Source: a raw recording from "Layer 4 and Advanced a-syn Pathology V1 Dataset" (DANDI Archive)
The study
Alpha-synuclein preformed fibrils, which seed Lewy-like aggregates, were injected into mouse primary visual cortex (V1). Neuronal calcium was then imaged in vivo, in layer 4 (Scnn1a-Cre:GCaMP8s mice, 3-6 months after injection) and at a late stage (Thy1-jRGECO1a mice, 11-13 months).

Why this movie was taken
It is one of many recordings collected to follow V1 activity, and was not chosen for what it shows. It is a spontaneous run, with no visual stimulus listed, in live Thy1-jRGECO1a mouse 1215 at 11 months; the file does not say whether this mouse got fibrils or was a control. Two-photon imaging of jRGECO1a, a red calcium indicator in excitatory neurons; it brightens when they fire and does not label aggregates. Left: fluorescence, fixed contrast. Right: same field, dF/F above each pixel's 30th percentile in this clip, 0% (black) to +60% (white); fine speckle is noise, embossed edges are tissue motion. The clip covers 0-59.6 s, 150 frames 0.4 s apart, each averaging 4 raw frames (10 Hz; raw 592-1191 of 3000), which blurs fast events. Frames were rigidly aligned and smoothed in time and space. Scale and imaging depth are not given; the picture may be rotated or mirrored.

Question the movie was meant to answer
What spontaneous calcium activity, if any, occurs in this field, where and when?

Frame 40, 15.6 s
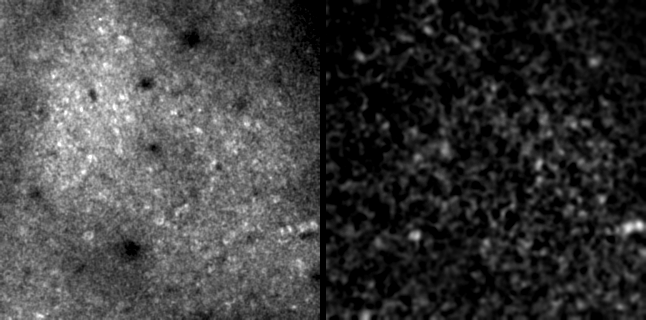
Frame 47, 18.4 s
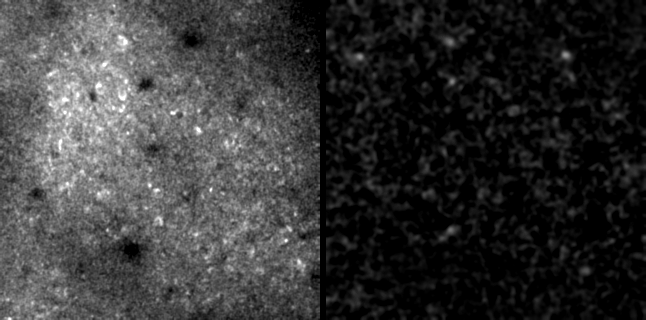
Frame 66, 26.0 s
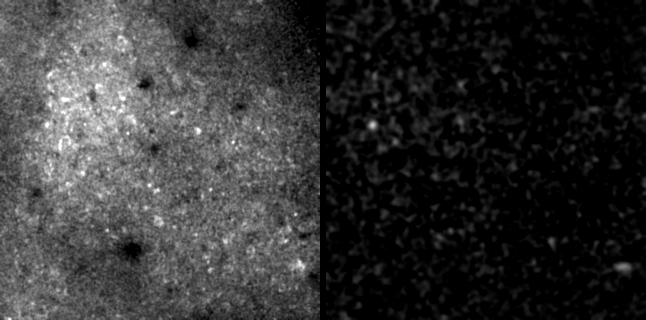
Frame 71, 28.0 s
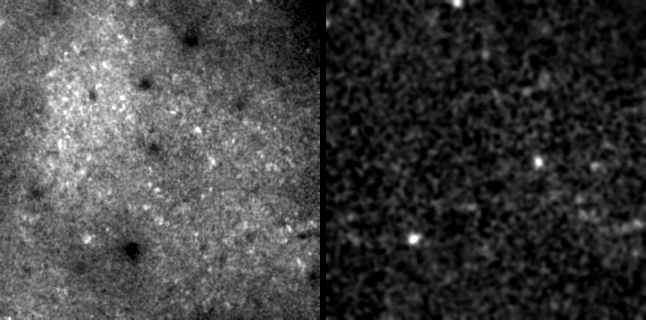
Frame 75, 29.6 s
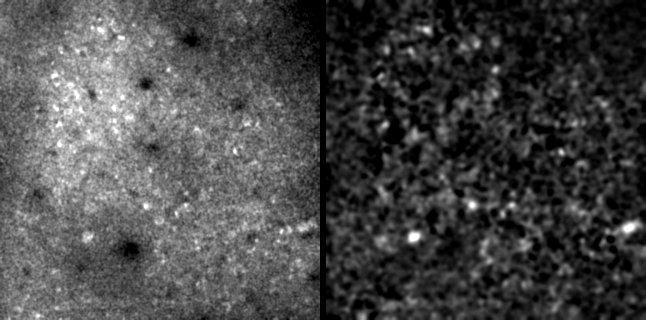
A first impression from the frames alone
Two distant cells light together three times, each time as a displaced episode ends. Seen: both sites are raised at 39.2 s, 47.6-49.2 s and 58.4 s, the corner profile often weakly. Each time the diffuse dF/F is falling after the larger episodes at 38.0, 46.0 and 55.2 s. The corner profile also peaks near 17.2 s after the 14.4 s episode; the ring-like soma then has at most a weak rise near 15.2 s. At 49.2 s the tissue is near rest and the soma is sharp while still bright. Inference: these could be neurons recruited as movement or arousal ends, by offset responses or release from suppression. The notes treat each firing separately and do not link the pair. The main alternative is that the returning tissue passes the same depth each time. Three coincidences in one minute is a small sample.

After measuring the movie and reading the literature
Two distant cells brighten as movements settle
In one minute of spontaneous mouse visual cortex activity, two far-apart cells brighten within a second of each other three times as the tissue settles after being displaced, but the tests cannot show that they are linked or that they respond to a movement ending.

What cannot be tested comes first. There is no running, pupil or whisker record, no structural label, and only 600 of 3000 raw frames. Whether the tissue displacement reflects movement, and whether firing follows its end, remains inference.

The first reader's observation holds. A ring-shaped soma and a corner profile, about 280 pixels apart in a 320-pixel field, brighten within 0.4-0.8 s of each other after 3 of 5 displacement episodes. These are real signals: at the same tissue match each site is bright at some times and dark at others, and at 49.2 s both stay raised with tissue at rest. Fixed contrast near the soma hardly changes in the 38 and 46 s episodes, but falls to 0.67 of rest at 55 s, making the third rise less secure. Return frames share some residual pattern, so a common depth path is not wholly excluded. Smoothing adds no lag but makes the order of the two weak.

The soma is not a movement-end cell: it also fires at 12.8 and 37.6 s, before displacement peaks, and at 42.8 s at rest. The corner lags displacement by 1.2 s with r=0.61, robust to dropping any episode, and no circular shift was as strong on its recovery statistic. Yet after allowing for selection among 82 sites, its fixed-position trace is not significant (p=0.135), and slow decay with no delay already correlates at 0.64, against 0.75 with a 0.8 s delay.

Is the pair special? My first comparison said no: a quarter of 3321 pairs were as correlated and 186 coincided three or more times. That pool contains motion-driven sites. Among 40 sites with clear at-rest transients, 60 of 780 pairs (19 of 250 far pairs) match it; at the strictest event threshold only two pairs coincide three times (0.3 expected, p=0.055). So this is an upper-tail pair, chosen after viewing. Removing displacement over 0-3.2 s lowers its correlation from 0.40 to 0.22 (p=0.16), or from 0.35 to 0.11 at fixed position (p=0.28); removing it only at zero lag changes nothing. Shared state is the best reading, at about 60%, with chance second.

The other movies of this mouse show different fields, and 1 of 5 others has a comparable episode. The record mentions nothing of this and no source paper was found. The nearest paper opened, PMC5030095, establishes movement-state modulation of V1 excitatory cells; what is left is one undescribed pair. The injection group is unknown, so nothing here concerns pathology.

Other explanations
1. Neurons recruited as movement ends (first reader): about 12% for the pair, perhaps 25% for the corner alone. For: corner lags displacement by 1.2 s, r=0.61; dropping any one episode leaves 0.61-0.70; a decaying response fits better with a 0.8 s delay (0.75) than none (0.64). Against: choosing the best of 82 sites, the fixed-position corner is not significant (family-wise p=0.135) and the soma is not (p=0.94). The motion-following corner trace passes (none of the shifts as large) but against a null from non-following sites, so this is not a fair correction. A slow decay with no delay already fits at 0.64. The soma fires at start, during displacement and at rest. The count of sites following three or more ends does not beat shifts (p=0.10).

2. Chance coincidence of independently active cells, selected after viewing: about 18%. For: 7.7% of clean pairs are as correlated; dropping the 48 s event lowers r to 0.25. Against: p=0.02 before selection.

3. Returning tissue passes the same depth: about 8%. For: return frames share residual pattern (whole field 0.16 against 0.00 before episodes; corner 0.19 against -0.06; soma 0.22 against 0.12); corner contrast drops to 0.50. Against: bright and dark states at the same tissue match; soma also fires at rest at 42.8 s. No structural label, so not excluded. The residual test could also reflect calcium.

4. Specific functional link between the two: about 2%. For: one of few strong far pairs. Against: partial r not significant; both have better-correlated partners among all sites (0.46 and 0.43).

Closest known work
PMC5030095 (opened, selected passages), nearest: mouse V1 two-photon imaging with measured running. Same: excitatory cells covary with movement state; in darkness 28% were locomotion responsive and 10% decreased. Differs: GCaMP6f, running recorded, no claim in passages read about a pair after movement. Left as new here: only one undescribed pair, with three coincidences.

PMC8643497 (opened, selected passages): striatal fibril seeding, S1; pairwise correlations rose during whisking in seeded mice. Differs: S1, group comparison, red reference channel; injection status of mouse 1215 is unknown.

PMC7318612 (opened, selected passages): axial motion alters V1 signals and their correlation with running. Same as rival 3; differs: synaptic boutons, vessel reference.

PMC11888233 (opened, selected passages): V1 spontaneous pair correlations in the dark across rest and running. PMC10278990 and PMC6565743 were opened for movement-end terms; nothing relevant appeared in the passages returned.

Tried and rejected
- Processing as source: dF/F display, rigid alignment (at most 3 px), 1-2-1 smoothing and 4-frame averaging should not create separate bright somata; smoothing alone gives zero lag. They do blur onsets, so the 0.4-0.8 s order is weak, and the 600-of-3000-frame excerpt limits the sample to five episodes. I used the left panel with gamma inverted; it is 8-bit.
- In-plane motion: local shift at most 1 px; following it keeps the events.
- "Many pairs coincide" (186 of 3321): withdrawn as the main argument, because clean sites give only 18, 6 or 2 of 780 by threshold.
- Corner offset locking with p<0.01: true for that trace alone, not established after site selection at fixed position (p=0.135).
- Field-wide offset population: not shown (p=0.10).
- Same-mouse repeat: different fields.
- Not run: full raw traces, behaviour alignment, structural label.

